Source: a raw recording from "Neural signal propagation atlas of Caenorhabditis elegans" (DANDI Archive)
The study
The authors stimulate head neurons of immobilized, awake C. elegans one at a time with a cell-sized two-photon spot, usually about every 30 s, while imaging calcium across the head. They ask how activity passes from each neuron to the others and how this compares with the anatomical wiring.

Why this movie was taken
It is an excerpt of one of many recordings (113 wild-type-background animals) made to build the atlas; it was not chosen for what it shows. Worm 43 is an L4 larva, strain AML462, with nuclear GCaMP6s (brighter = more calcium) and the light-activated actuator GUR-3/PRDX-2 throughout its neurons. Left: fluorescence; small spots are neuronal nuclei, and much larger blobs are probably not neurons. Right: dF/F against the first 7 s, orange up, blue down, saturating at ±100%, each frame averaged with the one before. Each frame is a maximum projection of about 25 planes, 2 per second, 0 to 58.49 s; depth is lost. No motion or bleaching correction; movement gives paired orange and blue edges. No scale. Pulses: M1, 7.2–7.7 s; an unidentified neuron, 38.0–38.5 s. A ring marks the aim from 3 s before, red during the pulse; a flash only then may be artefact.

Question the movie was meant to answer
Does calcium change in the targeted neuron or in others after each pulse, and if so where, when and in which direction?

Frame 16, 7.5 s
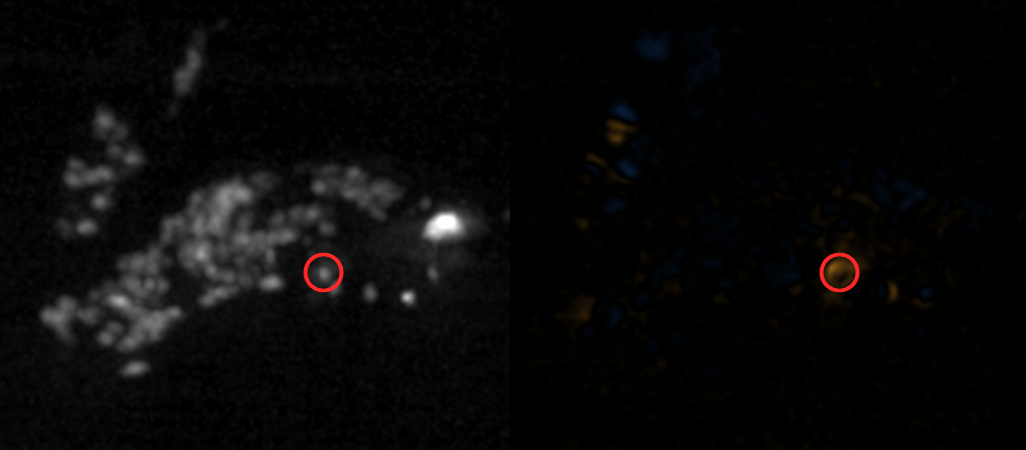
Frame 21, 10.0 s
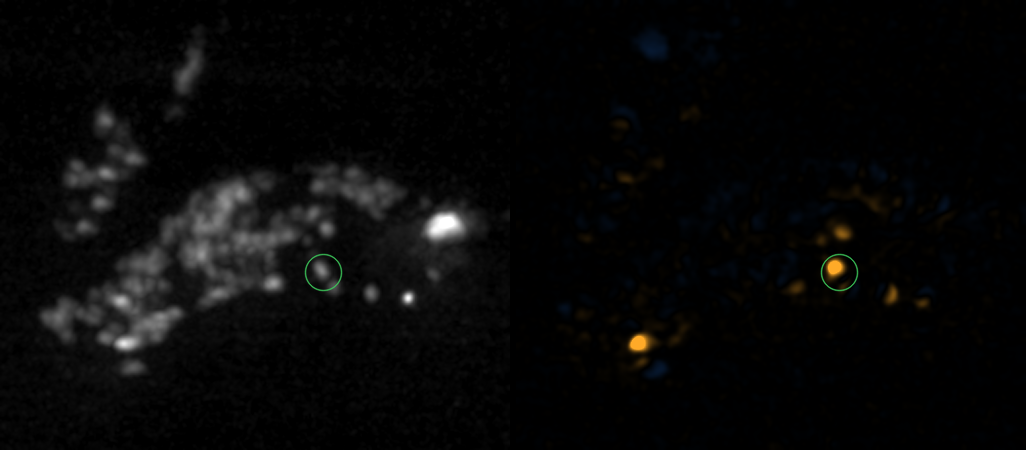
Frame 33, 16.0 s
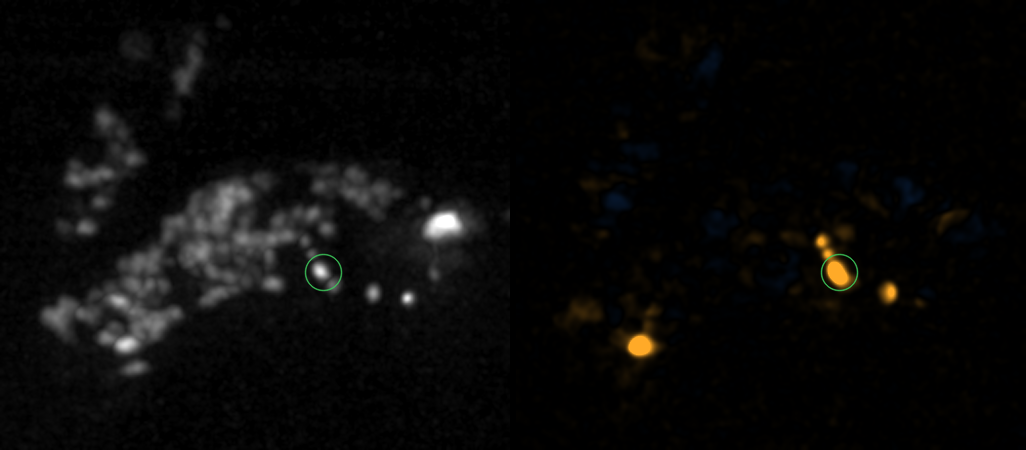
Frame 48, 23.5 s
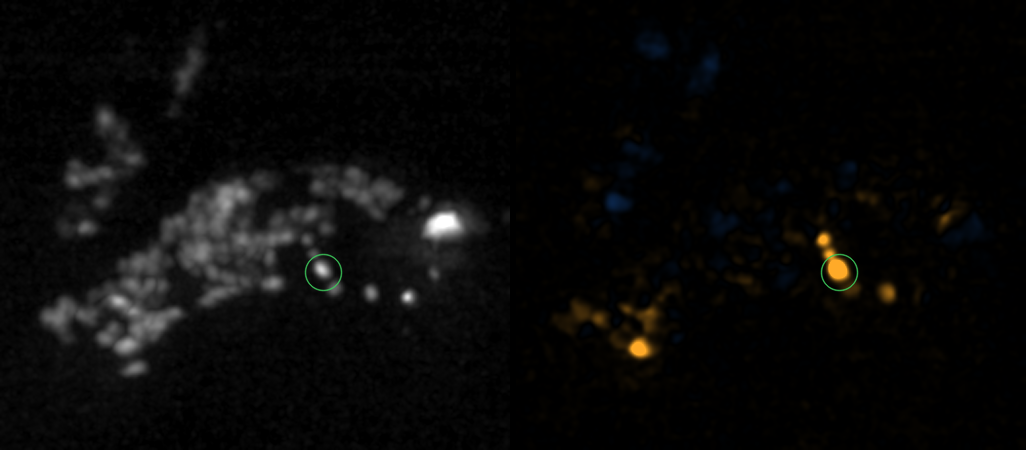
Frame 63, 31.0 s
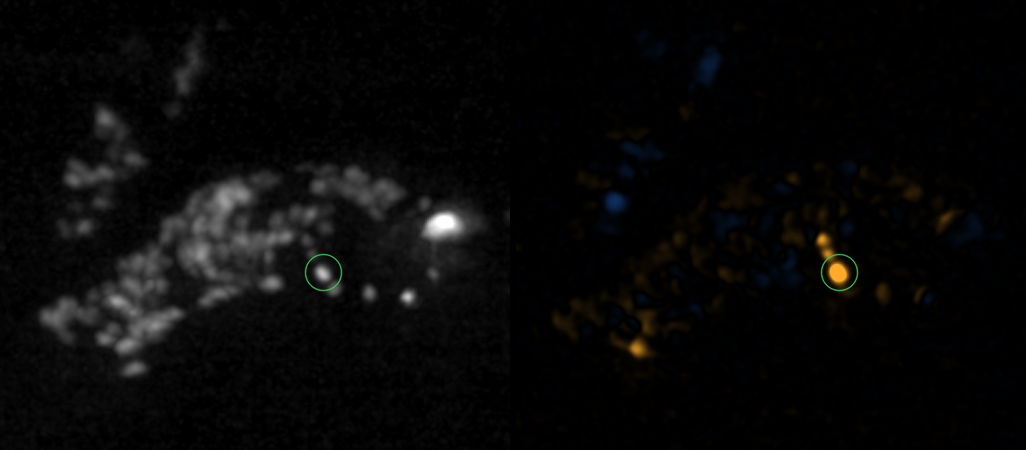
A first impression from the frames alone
A distant neuron rises ahead of M1's nuclear calcium and recovers long before M1. Seen: after the M1 flash this neuron leaves baseline at about 8.5 s, slightly before M1's own nuclear rise. It saturates dF/F by 10 s and is the only strong responder far from M1. By 31 s it has lost most of its rise, while M1 is still near four times baseline. Known: the pharyngeal circuit joins the rest of the brain through a narrow wired link (I1-RIP), and nuclear GCaMP6s lags voltage. Inference: either M1's voltage signal crosses the head in about a second and the follower adapts, or the follower is itself a pharyngeal neuron wired to M1, or its spontaneous activity coincided with the pulse. A fast, strong, isolated distant response that ends before M1's calcium does is unlike passive spread.

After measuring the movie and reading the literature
Distant neuron answers M1 pulse, then fades first
After one laser pulse on a throat neuron of one worm, one unidentified neuron far across the head brightened within about a second and faded while the targeted cell stayed bright; a known target of that throat neuron is the simplest explanation, but with one trial neither the cause nor which cell rose first is established.

What cannot be tested comes first. There is one M1 pulse in one worm; none of the five other films opened has a marked M1 pulse, the follower is not named, and depth is lost. So cause, identity and mechanism are untested.

M1 is a pharyngeal motor neuron. Its cell body lies in the rear bulb of the pharynx and its axon reaches nearly to the front (PMC3815062). After the pulse M1 rose, with three smaller spots near it, and so did one nucleus about 100 raw pixels away. That nucleus showed no laser flash, doubled by 9 s and tripled by 12.5 s. It was the only one of 62 detected nuclei to show a large rise both far from M1 and within 3 s of the pulse. By 31 s it kept about a fifth of its rise and M1 almost four fifths. It did not rise again after the second pulse.

The claim that it rose before M1 does not survive. Best estimates put it 0.02-0.5 s ahead at onset, and it appears to climb faster, but a volume takes 0.5 s and the two depths are unknown; with that allowance the lead at 10, 25 and 50% of plateau includes zero. Even a true lead in nuclear calcium would not show that the signal outran M1.

Ordinary wiring is the best account, at about 60%. M1 synapses on eight pharyngeal neuron classes (PMC8331187), several with cell bodies in the front bulb (established anatomy), in about the right direction if this end is anterior (inference). Its axon covers the distance, so distance alone is not surprising. M1 also contracts the pharynx in this preparation, so mechanical feedback is possible. Recovery before M1 fits a transient drive or different calcium handling; adaptation is not shown.

Chance is the main rival, at about 18%. Six marked pulses in the other stable films had no distant rise this large within 3 s. But two distant, unlocked rises above the same threshold occurred in five stable films, less than half as big. They imply roughly 2% per pulse, but about 15-17% across the eight pulses from which a striking event could have been picked.

Projection could mix this nucleus with one at another depth: its centroid shifts about five display pixels at peak, so its fold change is uncertain. Frame-averaging affects the right-hand panel only; these measurements used the left. The short excerpt hides M1's other pulses and the follower's longer history. None of these would easily make the whole rise.

The source plots averaged responses and notes that they vary, but no passage read describes this follower. It is a clean single example of what the atlas was built to measure. Naming the cell and checking M1's other pulses in the deposited data would settle it.

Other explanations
1. Coincident spontaneous activity (about 18%). For: n=1; two distant, unlocked rises >0.7 (this film at 46 s, 0.81; worm 34 at 49 s, 0.82) in about 257 s of evaluable film give roughly 2% for any one 3 s window, and about 15-17% that at least one of the 8 marked pulses in these stable films is followed by one by chance, which matters because this event was picked for notice. Rises of 0.4-0.6 are commoner. Against: the follower's rise (1.79 on the same scale) is over twice either.
2. Indirect drive, M1 contracting pharyngeal muscle and a mechanosensory cell following (about 10%). For: contraction after M1 pulses in the source's Supplementary Video 1 caption. Against: not separable here.
3. An extrapharyngeal neuron reached through I1-RIP or peptide (about 8%). For: position among anterior ganglion nuclei; the source's M3L to URYVL. Against: a shorter known path exists.
4. Off-target light or optics (about 2%). Against: no flash at the follower at 7.5 s (0.94x).
5. Movement, focus or projection as the whole cause (about 2%). For: centroid shift of about 5 display px. Against: three-fold, seconds-long change in place; neighbour at (117,300) stays within about 1.35x.

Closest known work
Nearest: PMC8331187 (opened in passages): M1 rises with light, its optogenetic activation can cause spitting, and it synapses on eight pharyngeal neuron classes. Same neuron and probable route; differs in that the passages read show no calcium recorded downstream of M1. Left as new: only a single-trial time course of one unnamed follower. PMC10632145 (opened in passages): same dataset and general effect, averaged. PMC3815062 (opened): M1 anatomy. PMC8989417 (opened): pharyngeal network linked to the rest through RIP. PMC11228852 (opened): strain and actuator. PMC12642682 (opened): pharyngeal neurons as an autonomous network; no M1 response. PMC4546535: tried, not in the open collection, not read.

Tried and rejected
Follower before M1 as a true order: unresolved, intervals include zero once scan-time offset is allowed. My first draft's "firmer" half-rise lead is withdrawn for the same reason. My first draft counted five background rises as comparable; a check shows three are targets' own responses, and one distant unlocked rise in the main film had been left out. Raw M1 peak trace: noisy through movement, so disc sums and same-parity frames were added. Laser scatter: rejected, no flash at follower. Worm 38 event count: movement, discarded.

